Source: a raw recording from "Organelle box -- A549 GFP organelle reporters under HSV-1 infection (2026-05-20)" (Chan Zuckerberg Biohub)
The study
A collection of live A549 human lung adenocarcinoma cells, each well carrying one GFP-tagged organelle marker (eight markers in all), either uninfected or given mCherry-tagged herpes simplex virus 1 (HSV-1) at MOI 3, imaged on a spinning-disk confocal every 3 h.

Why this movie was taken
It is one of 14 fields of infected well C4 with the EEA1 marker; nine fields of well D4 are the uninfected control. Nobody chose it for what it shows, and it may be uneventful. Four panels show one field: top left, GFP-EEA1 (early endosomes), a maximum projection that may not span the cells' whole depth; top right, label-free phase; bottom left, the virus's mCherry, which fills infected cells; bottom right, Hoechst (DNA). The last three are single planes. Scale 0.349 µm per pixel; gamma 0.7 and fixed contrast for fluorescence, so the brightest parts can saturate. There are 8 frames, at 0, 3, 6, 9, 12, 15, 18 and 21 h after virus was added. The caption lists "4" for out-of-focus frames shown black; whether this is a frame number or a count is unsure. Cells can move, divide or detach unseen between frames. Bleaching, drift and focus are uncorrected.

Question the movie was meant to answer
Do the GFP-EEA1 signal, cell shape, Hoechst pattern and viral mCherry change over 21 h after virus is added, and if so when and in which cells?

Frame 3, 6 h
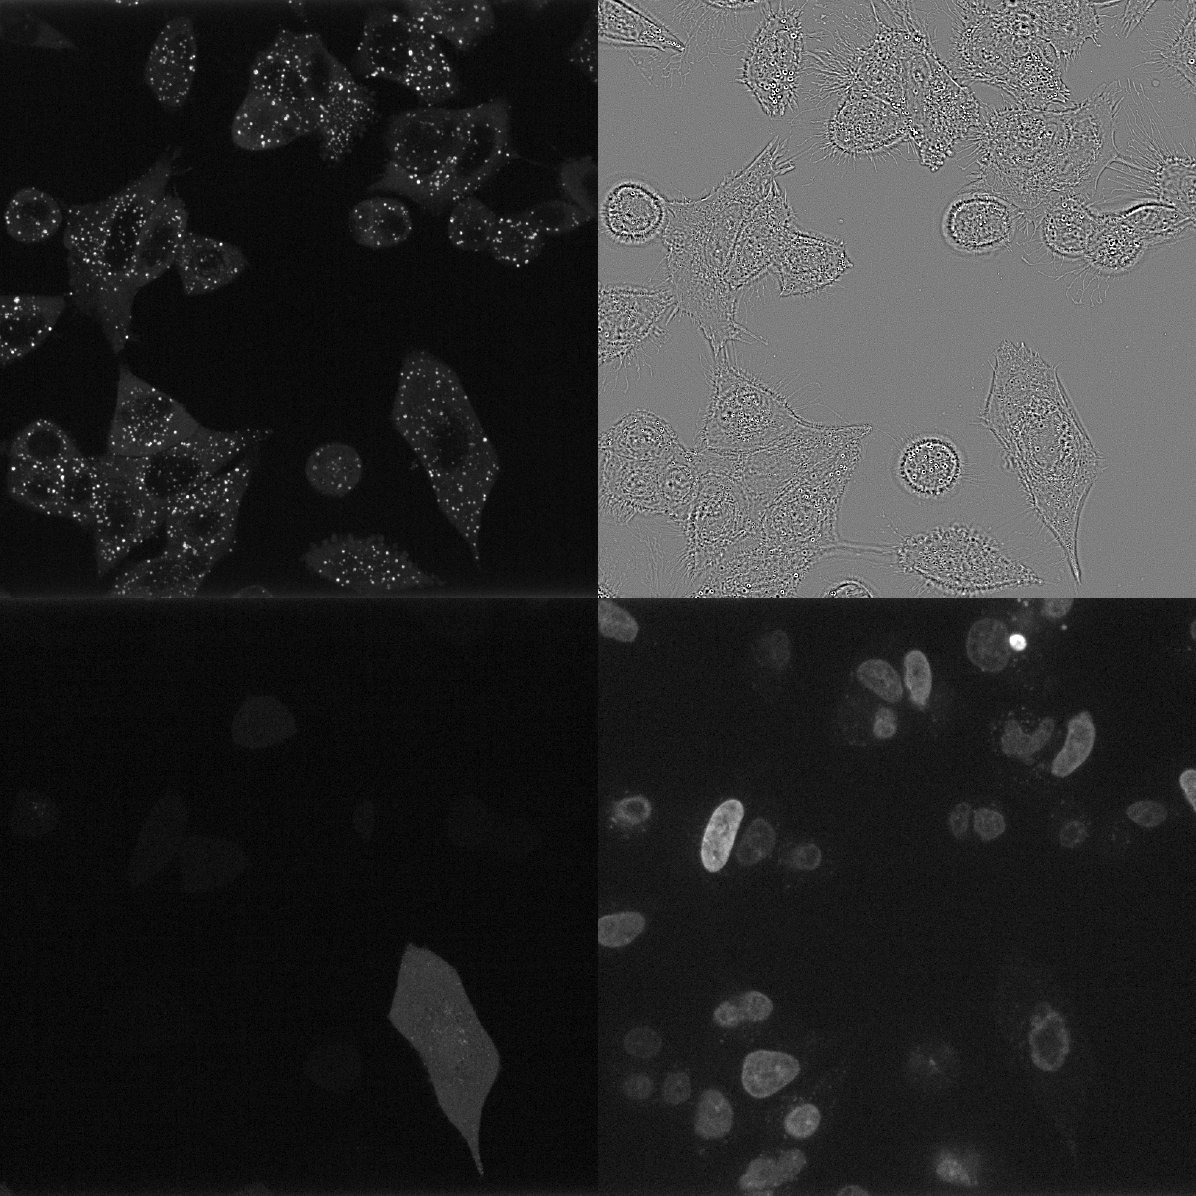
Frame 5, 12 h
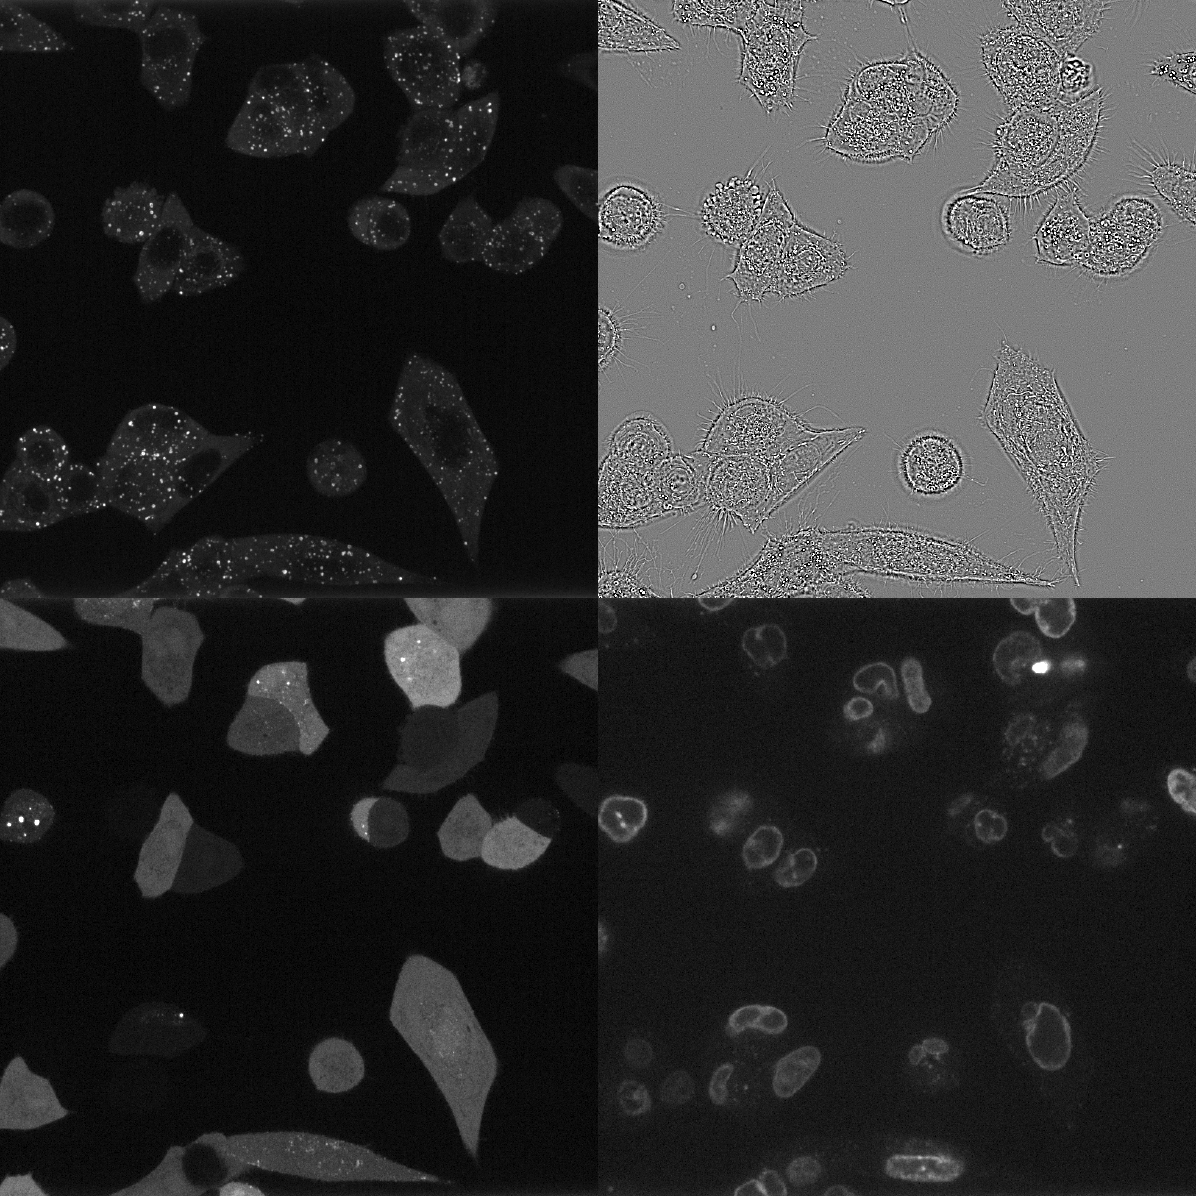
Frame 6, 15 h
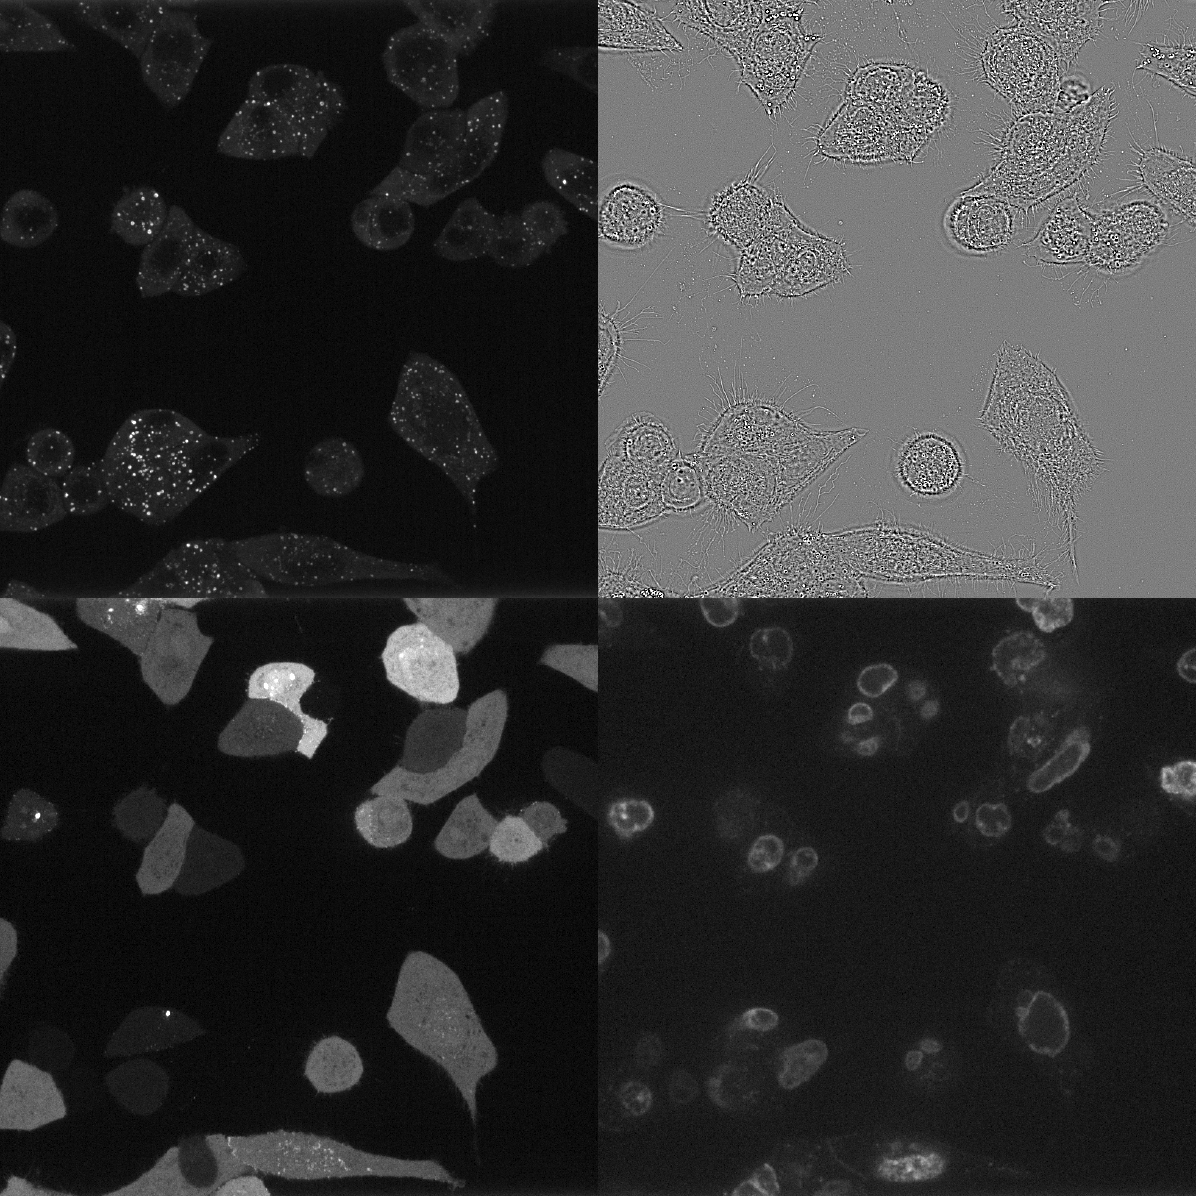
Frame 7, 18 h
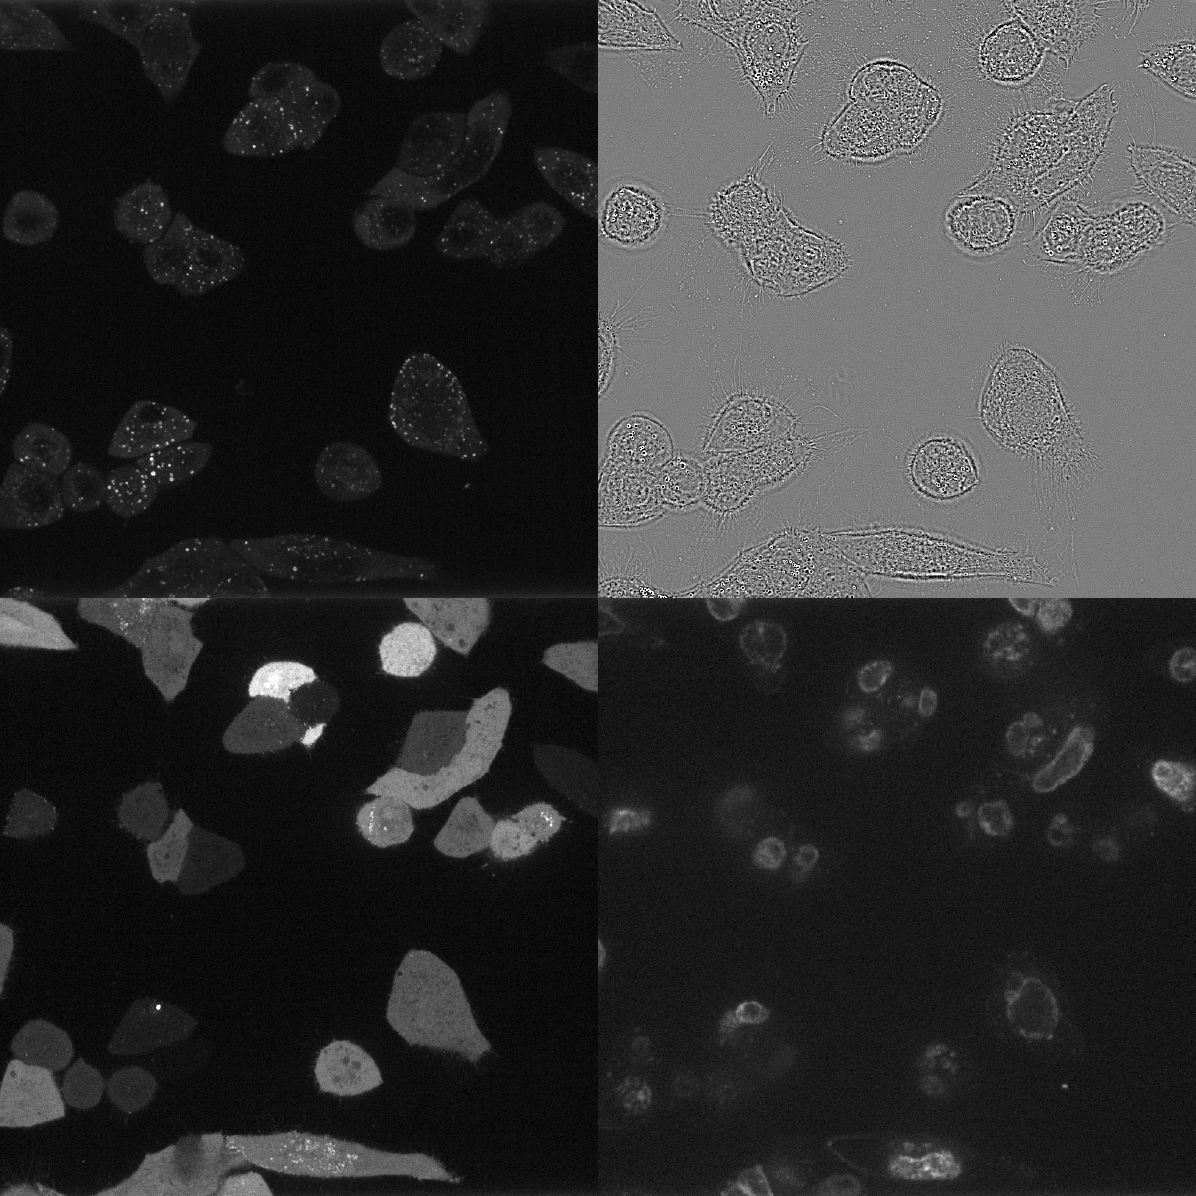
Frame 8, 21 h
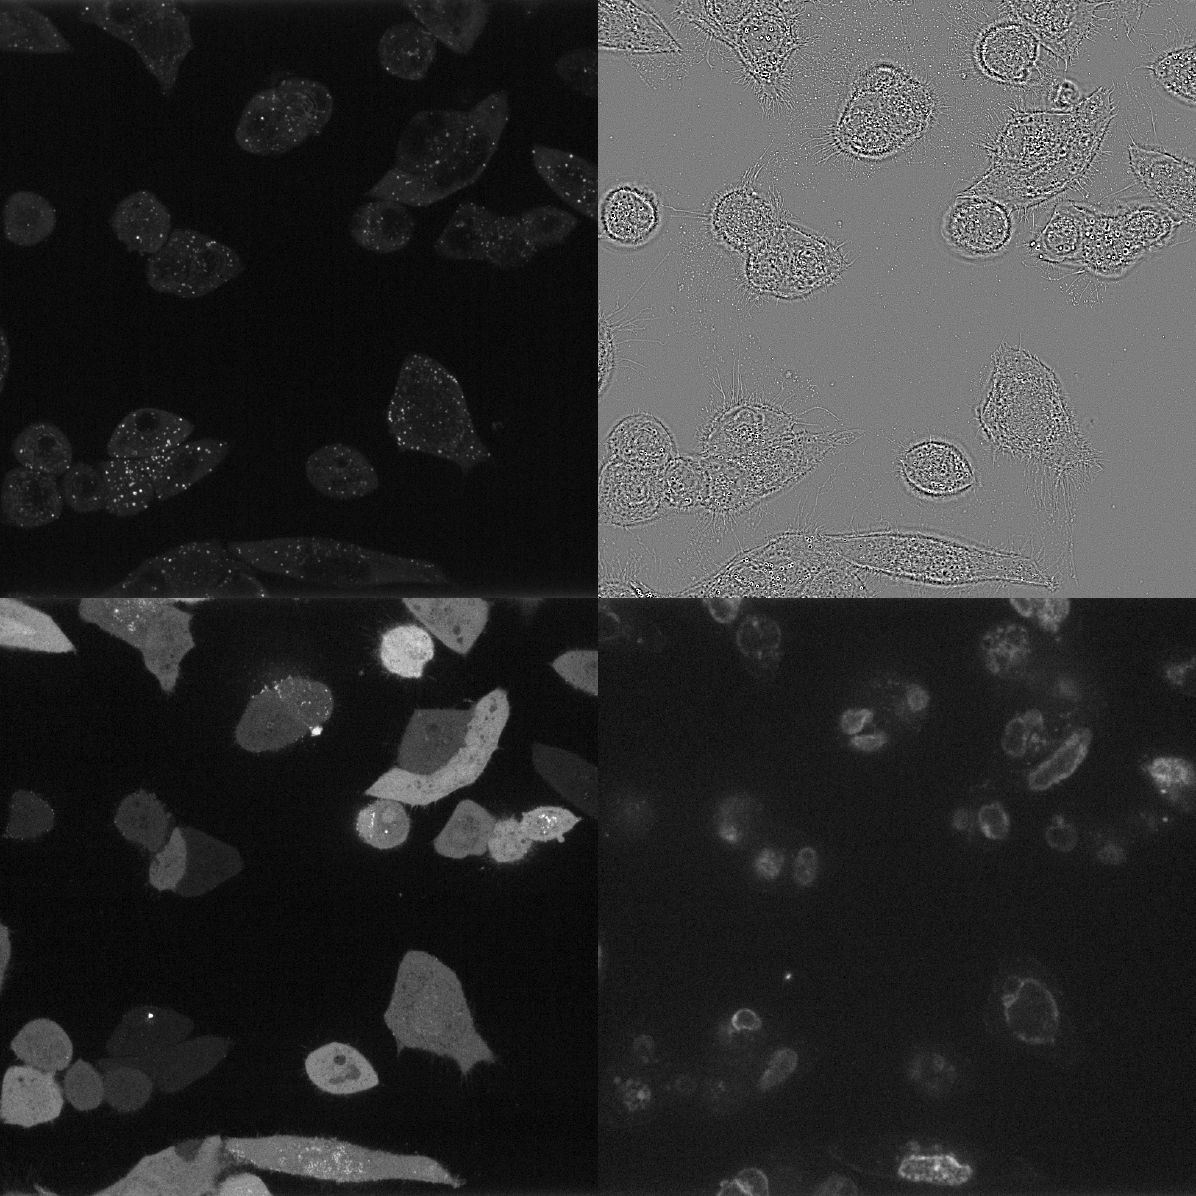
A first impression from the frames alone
A heavily infected cell is indented, divided into two visible parts and lost, and a weak neighbour then carries bright specks along the former contact. Seen: at 12 h the bright cell has a continuous outline. At 15 h a dark concavity cuts into it. At 18 h its mCherry is a cap plus a separate small piece on either side of a rounded, nearly mCherry-free body. At 21 h the bright cell is gone except for a remnant, and the formerly dark cell is dimly positive with a row of bright specks along the side that faced the lost cell. Inference: the neighbour may have pushed into or over the dying cell and nibbled or engulfed parts of it (trogocytosis or efferocytosis). That could carry viral material into a weakly expressing cell. Overlap in a single plane, or simple retraction around a round neighbour, could give the same shapes.

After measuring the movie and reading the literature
Infected cell parts in view, then mostly disappears
In one group of three HSV-1-infected A549 cells, the brightest cell narrowed where a rounding neighbour touched it, appeared as two pieces in one optical plane and was then gone except for a small bright piece, but the images cannot tell whether the neighbour took up any of it or simply lit up from its own infection.

The tests that would settle this cannot be run: mCherry is one plane, frames are 3 h apart, and there is no membrane or lysosome marker. There is one event, among about nine groups of touching positive cells in this field, and the infected movies opened stop at 6 h.

Three cells make up the group. A is the bright cell, B its steady dim partner, and C a third cell, almost free of viral mCherry at 12 h but with its own GFP body and nucleus.

The description is right. A is one strip around B at 12 h. At 15 h a notch facing C leaves a neck of about 2.5 µm. At 18 h the plane shows a nucleated cap and a smaller piece without Hoechst, separate at all four thresholds. At 21 h the cap and its nucleus are gone and a piece of about 90-110 pixels remains, still bright. Because this is a single plane, the 18 h pieces could be joined above or below. The loss could also be A lifting out of focus, though GFP at its old place falls from 14.9 to 5.3.

The meaning stays open. C was already rising before A was lost, about 3 then 8 after removing haze, and reached 35.6 at 21 h. Of nine comparison cells, three had a 3-h rise as large as C's last one and six had one of at least 2.9-fold. B did not change. Own infection is therefore enough. Against it, C's final step is proportionally the steepest of all in that interval, and another pair in the field may have mixed its mCherry.

The specks are real: three uninfected movies have almost none. Part of the row facing the lost cell is on B's rim, and three specks lay on A's edge facing B at 15 h. But none lay on the edge facing C after edge correction, and C has more high-contrast specks than 11 other regions, though three were there at 18 h. They do not favour EEA1 spots. Simulation says a match of nine in 24 would nearly always be seen and of three usually missed. The surviving piece lost about two thirds of its in-plane signal, so transfer to C is not excluded by amount.

I favour rounding and retraction, then lysis or detachment, at about 60%, with uptake by C at about 20%. The record does not mention it and no source paper was found. Lobe scission, engulfment by neighbours and squeezing of infected cells are known elsewhere. What is left as new is one example, with its cause untested.

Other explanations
1. C took up bits of A (trogocytosis or efferocytosis), about 20%. For: speck surplus in C, its steep last step, and the remaining piece's fall in in-plane total from about 49,500 to 14,800, similar in size to C's estimated gain, so the budget does not exclude transfer. Against: the piece stays outside C; part of the speck row is on B; 3 specks were in C before the loss; no enrichment of EEA1 at 24 specks (2.37 against random 3.13, p = 0.76). Simulation: that test would catch 9 of 24 on EEA1 98% of the time, 6 of 24 76%, 3 of 24 32%, with channels aligned to 0.2 px. A projection and non-EEA1 compartments still limit it.
2. C gained soluble mCherry by fusion or leakage, about 10%. For: steep last step; elsewhere a bright crescent and dim round cell (near 365-390, 230) became one even level between 12 and 15 h, which may be such mixing. Against: C rose before the loss and stays distinct from B, which does not change.
3. Out-of-plane joining: about 25% for the 18 h picture, lower for 21 h.
4. C actively squeezes A: about 10%, cannot be separated from rounding at 3 h intervals. Rivals 3 and 4 can coexist with the others.
5. Bleed-through, autofluorescence, saturation or drift: under 2%.

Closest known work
Nearest opened: PMC7956485 (passages read), review of trogocytosis between non-immune cells including scission of germ-cell lobes in C. elegans. Same: a lobe is separated at a neighbour. Differs: the lobe is ingested there; here the piece stays outside.
PMC6695441 (passages read): non-professional phagocytosis in 21 normal cell lines. Same: neighbours can take up dying cells. Differs: whole round cells with a crescent host nucleus, necrotic prey, no virus.
PMC9257086 (passages read): uninfected cells squeeze out bacterially infected epithelial cells. Same: neighbours press infected cells that are then lost. Differs: collective, bacterial, no severing.
PMC12455958 (passages read): single-cell variation in HSV-1 output; no contacts.
PMC10837083 (not opened, abstract only): Salmonella-infected enterocytes taken up by neighbouring epithelial cells.
PMC10165398 (not opened, abstract only): rounding and retraction fibres during detachment, the likely ordinary process.
Left as new: only one example of parting and loss at a contact between unevenly HSV-1-infected cells.

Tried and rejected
My own claim that more than 15 specks lined A's border with B at 15 h: withdrawn after edge correction, 3 facing B, 0 facing C, 0 on the free edge. Two comparison cells for C's rise dropped: roundDim (may have mixed with its bright neighbour) and bot_dark (lies over or in another cell). The claim that the piece must have been severed because it kept its fill: narrowed, since lift-off of A is not excluded. EEA1 coincidence: negative; the bottom-strip puncta gave no clear coincidence either. Low-threshold speck counts, about 1,000 per frame, mostly texture and edges: not used. Engulfment of the remaining piece: not supported, it lies at the outer B/C junction at 21 h.

